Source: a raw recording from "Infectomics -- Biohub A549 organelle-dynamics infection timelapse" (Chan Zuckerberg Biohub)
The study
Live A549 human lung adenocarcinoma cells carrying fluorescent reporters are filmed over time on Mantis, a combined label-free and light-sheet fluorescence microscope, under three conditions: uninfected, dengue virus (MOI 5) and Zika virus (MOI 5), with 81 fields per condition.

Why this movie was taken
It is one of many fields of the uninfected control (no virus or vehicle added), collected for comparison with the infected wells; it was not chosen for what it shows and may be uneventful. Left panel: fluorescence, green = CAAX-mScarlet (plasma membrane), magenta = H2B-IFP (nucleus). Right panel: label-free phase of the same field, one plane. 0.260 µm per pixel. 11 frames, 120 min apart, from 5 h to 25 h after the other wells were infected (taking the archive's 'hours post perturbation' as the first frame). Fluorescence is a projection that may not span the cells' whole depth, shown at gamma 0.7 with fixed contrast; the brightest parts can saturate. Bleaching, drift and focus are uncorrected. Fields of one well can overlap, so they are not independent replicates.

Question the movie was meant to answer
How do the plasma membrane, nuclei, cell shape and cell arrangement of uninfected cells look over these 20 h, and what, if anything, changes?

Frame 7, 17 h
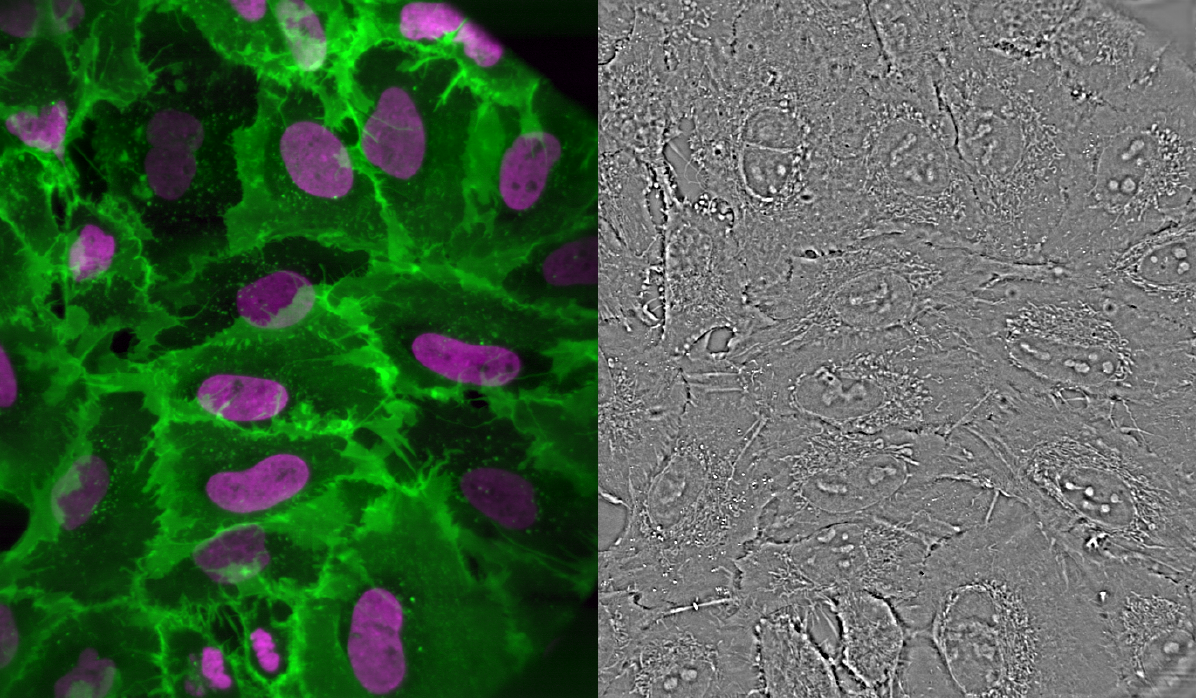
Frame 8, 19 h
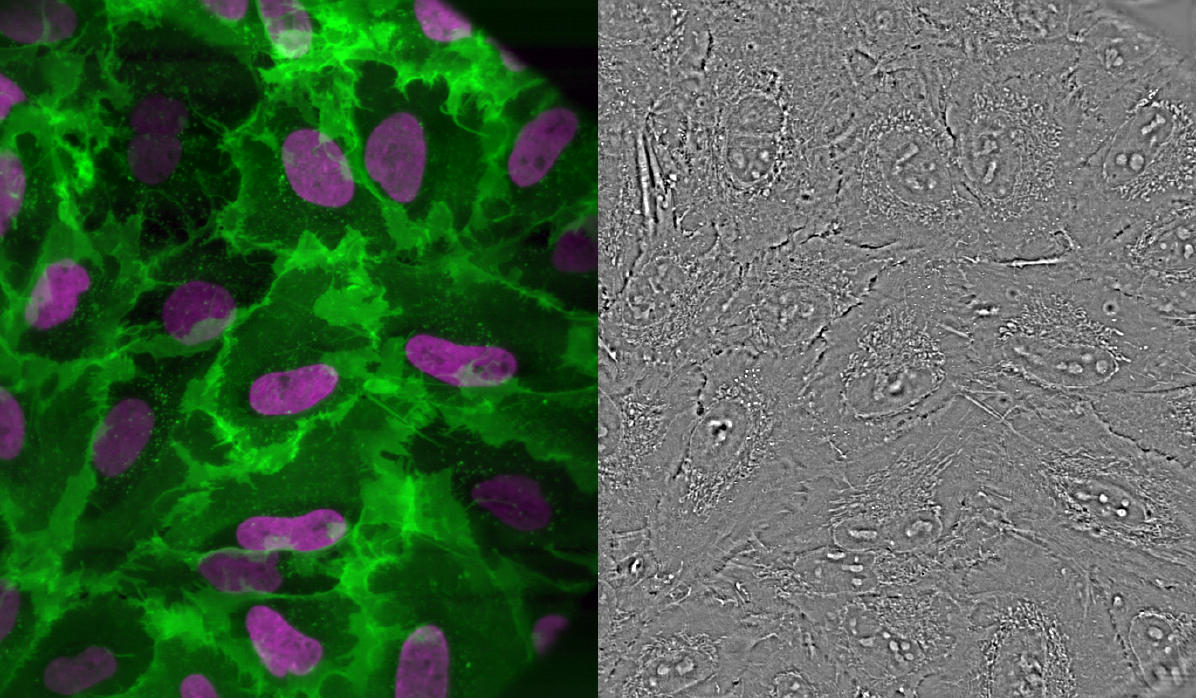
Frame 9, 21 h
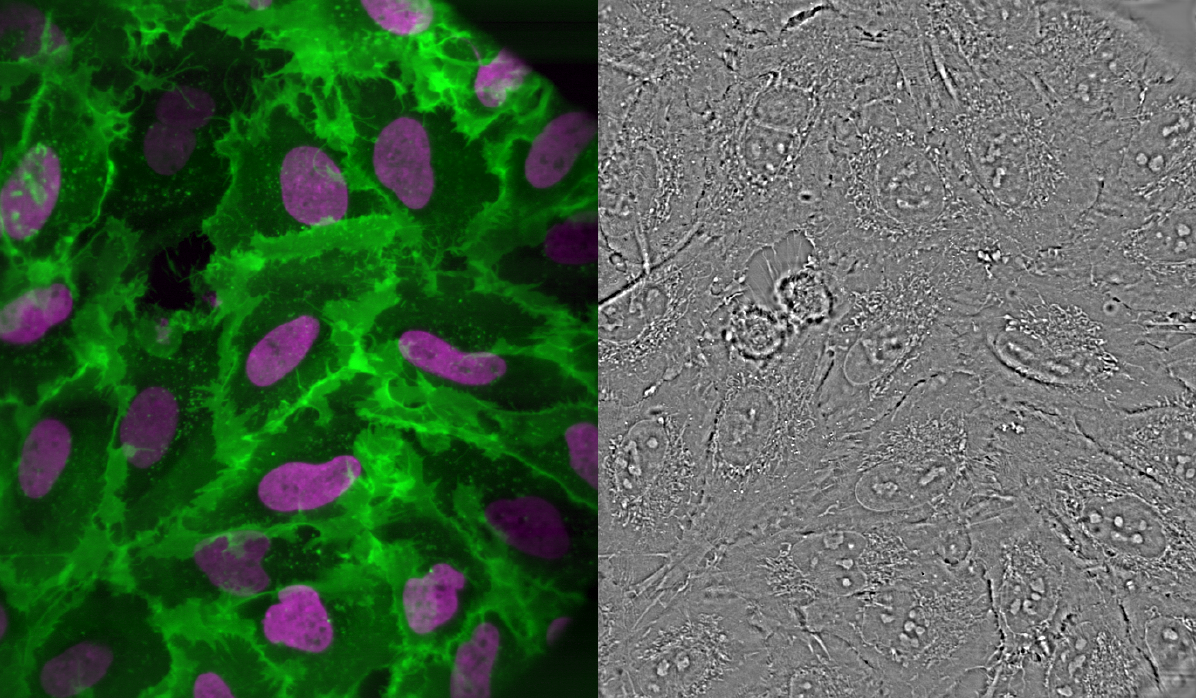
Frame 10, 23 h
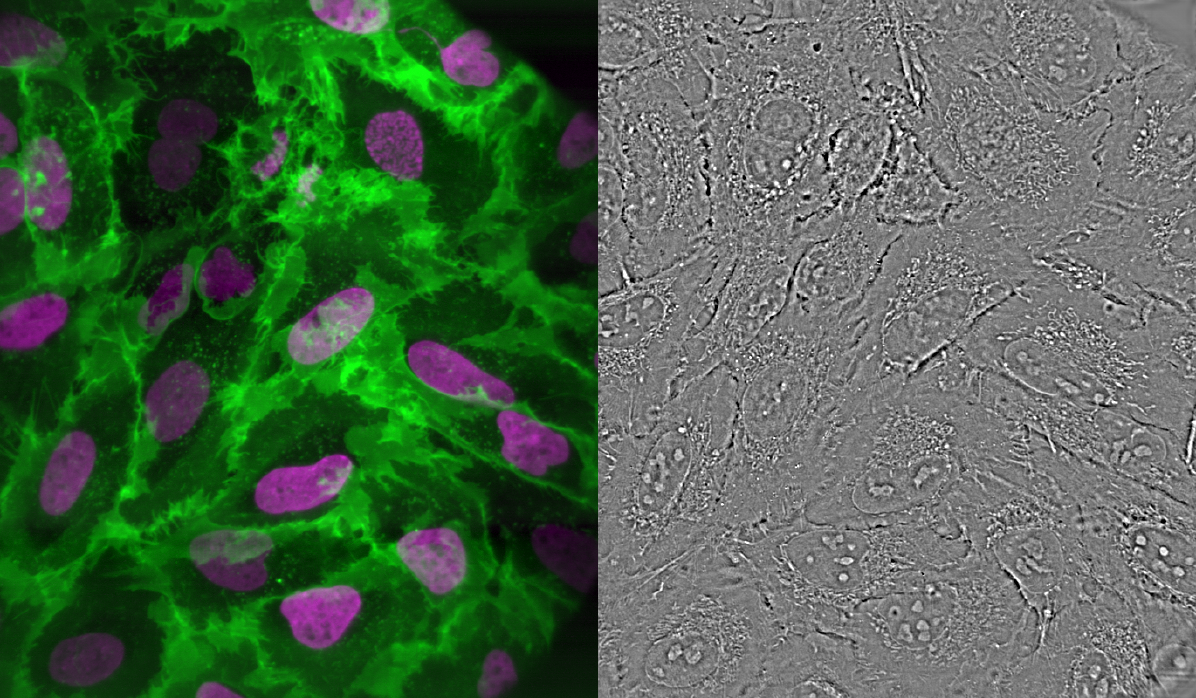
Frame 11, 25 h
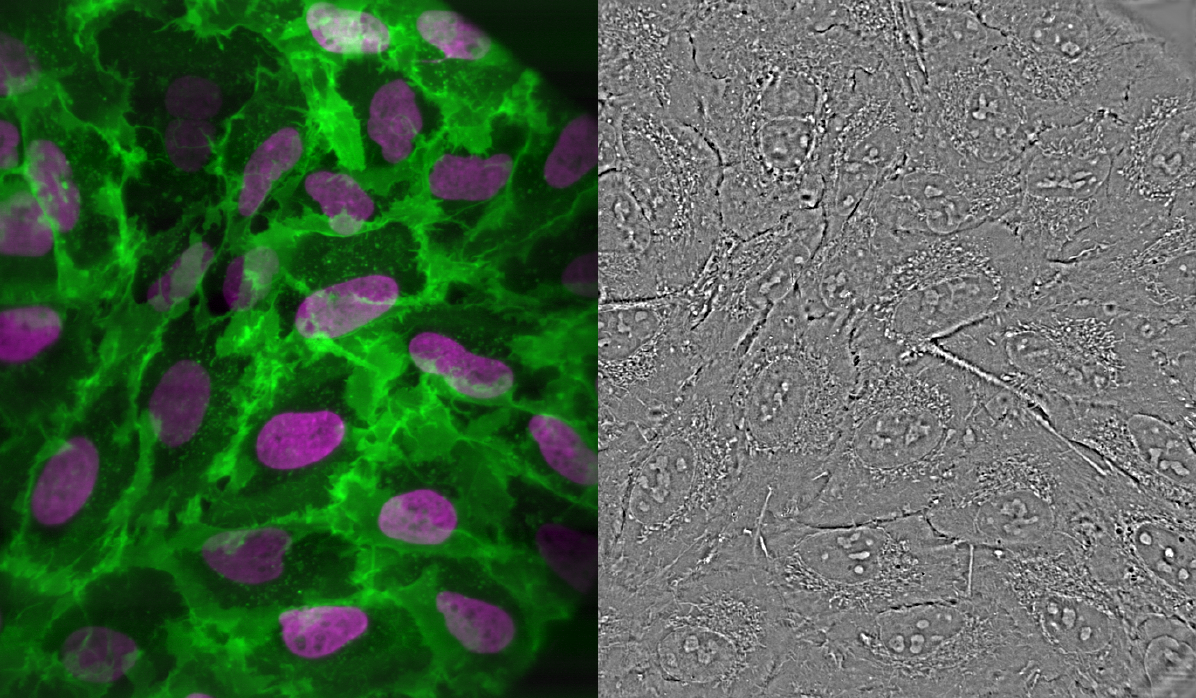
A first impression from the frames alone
A probable chromatin bridge joins two interphase-looking sister nuclei for hours, then seems to break or fade. Seen: two H2B-bright nuclei pressed end to end at 17 h are linked by a thin H2B strand at 19 h. The strand is stretched over about 15 µm at 21 h and still nearly links the nuclei at 23 h. By 25 h it is a tail on one nucleus. Known: in other human cells, some chromatin bridges outlast telophase, and their breakage can cause DNA damage and micronuclei. Inference: the nuclei are sisters from a faulty segregation in an uninfected cell, and the bridge breaks as the daughters crawl apart. Such events in the control set the background for any virus-linked genome instability.

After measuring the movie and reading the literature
DNA thread joins two probable sister nuclei
In an uninfected lung cancer cell culture, one pair of nuclei that had probably just arisen by cell division was still joined by a thin chromatin thread about two hours or more later, and one of them ended with a tail; this is a well-known result of faulty cell division, and whether the thread snapped was not seen.

First, what could not be tested. Only projections at 2 h intervals are available, so the division itself, the depth of the thread, and the moment of any break are unseen. Everything below concerns one pair of nuclei.

The thread is real. A neighbouring field of the same well contains the same cells in a different image, and a line of H2B is present at 19, 21, 23 and 25 h in both. In all eight images its median signal exceeds every one of 100 paths traced through background, and it does not follow the membrane channel, although membrane signal is higher at the thread in the second field at 19 and 21 h. At 19 h it joins both nuclei without a gap in both fields. That is the only time at which continuity is shown. Projection could still superimpose two tails.

The nuclei are probably sisters. The neighbouring field shows one bright, coarsely textured nucleus at its top edge at 15 h; at 17 h two bright nuclei are pressed together there, one lobed and pointed towards its partner. The frame edge cuts them, so entry from outside is not excluded.

The ending claimed by the first reader needs narrowing. The line is already interrupted or very thin at 21 h, when the nuclei are about 16 µm apart. The gap is smaller at 23 h. At 25 h one nucleus bears a tail 5-7 µm short of the other, but the nuclei have come to within 7-8 µm. Against a clean break, a path traced at 25 h in the main field never falls to background, though nuclear blur could explain that. Published work also warns that stretched bridges lose fluorescent histone signal. So breakage is little better than even, and breakage by the cells crawling apart is unsupported.

No second clear long bridge appeared in four other movies, two uninfected, one Zika and one dengue. Four other post-division pairs examined at the same contrast showed no thread, though one had chromatin fragments and one had buds. The detector misses short bridges. No rate or comparison with infection follows.

The record has no paper. The nearest paper opened, PMC7347108, filmed induced bridges lasting a median of about 10 h and broken by actomyosin force; others found persistence into early G1 or breakage within mitosis. What is left is one unprovoked example in uninfected A549, a useful caution that control wells contain such events.

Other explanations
1. Bridge still intact at 25 h, H2B-depleted or outside the projected depth: about 45% of the bridge reading. For: the gap narrows from 21 to 23 h; main-field path pixels at 25 h stay above background. Against: nuclei are near each other at 25 h, when stretch should be low, and no stub is seen on the left nucleus.
2. Already broken by 21 h, two stubs lying close: about 25%, a sub-case of separation. For: a gap in both fields at 21 h. Against: few path pixels reach background and the stubs are near each other at 23 h.
3. Projection overlap: two separate tails at different depths look joined: about 5%. Against: both fields agree at 19 h. But both are projections, so this does not exclude it.
4. Tail drawn from a nucleus by migration, unrelated to division: about 5%. Against: the strand reaches both nuclei at 19 h.
5. Binucleate or one lobed nucleus separating: about 5%. Against: CAAX-bright borders lie between the nuclei and they separate by about 16 µm. A thin cytoplasmic link cannot be excluded.
6. The nuclei entered together from outside the frame and are not sisters: about 10%. Against: the single bright nucleus of 15 h is gone at 17 h.

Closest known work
Nearest: PMC7347108 (opened, passages). Induced chromosome bridges filmed with GFP-BAF persist into interphase (median life about 10 h), show taut and slack segments, and break by actomyosin force; fluorescent histone signal is compromised by stretching. Same: interphase bridge, uneven signal, later loss of connection. Differs: induced, BAF, often over 100 µm.
PMC4718638 (opened): bridges in vHMEC, PtK1 and HeLa rarely break in anaphase and persist into early G1; fixed cells.
PMC8505897 (opened): induced bridges; many mitotic discontinuities are real breaks by gammaH2AX, some bridges reach interphase.
PMC2851613 (opened): HeLa H2B-GFP time-lapse with and without hydroxyurea; micronuclei and buds from bridges.
PMC12528419 (abstract only): bridged daughter nuclei are under LINC-actin tension.
Left as new: only one unprovoked example in uninfected A549 by live H2B. Title and abstract searches found no such film, which is weak evidence of absence.

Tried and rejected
A first ridge filter was swamped by false hits. A top-hat detector gave 33 hits in six movies; it recovered this strand in 7 of 8 field-by-time images and missed the short 19 h strand in the second field, so it is blind to short bridges; other hits were mainly edge-cut nuclei, puncta or faint lines. Integrated H2B as a test of equal DNA content was dropped: nuclei are edge-cut and totals for the same nucleus differ between fields (225k v 175k, 222k v 301k at 23 h). Geodesic paths favour bright pixels, so they can bridge a true gap; component gaps and path counts are both reported. Whether the strand shows in phase was not tested.

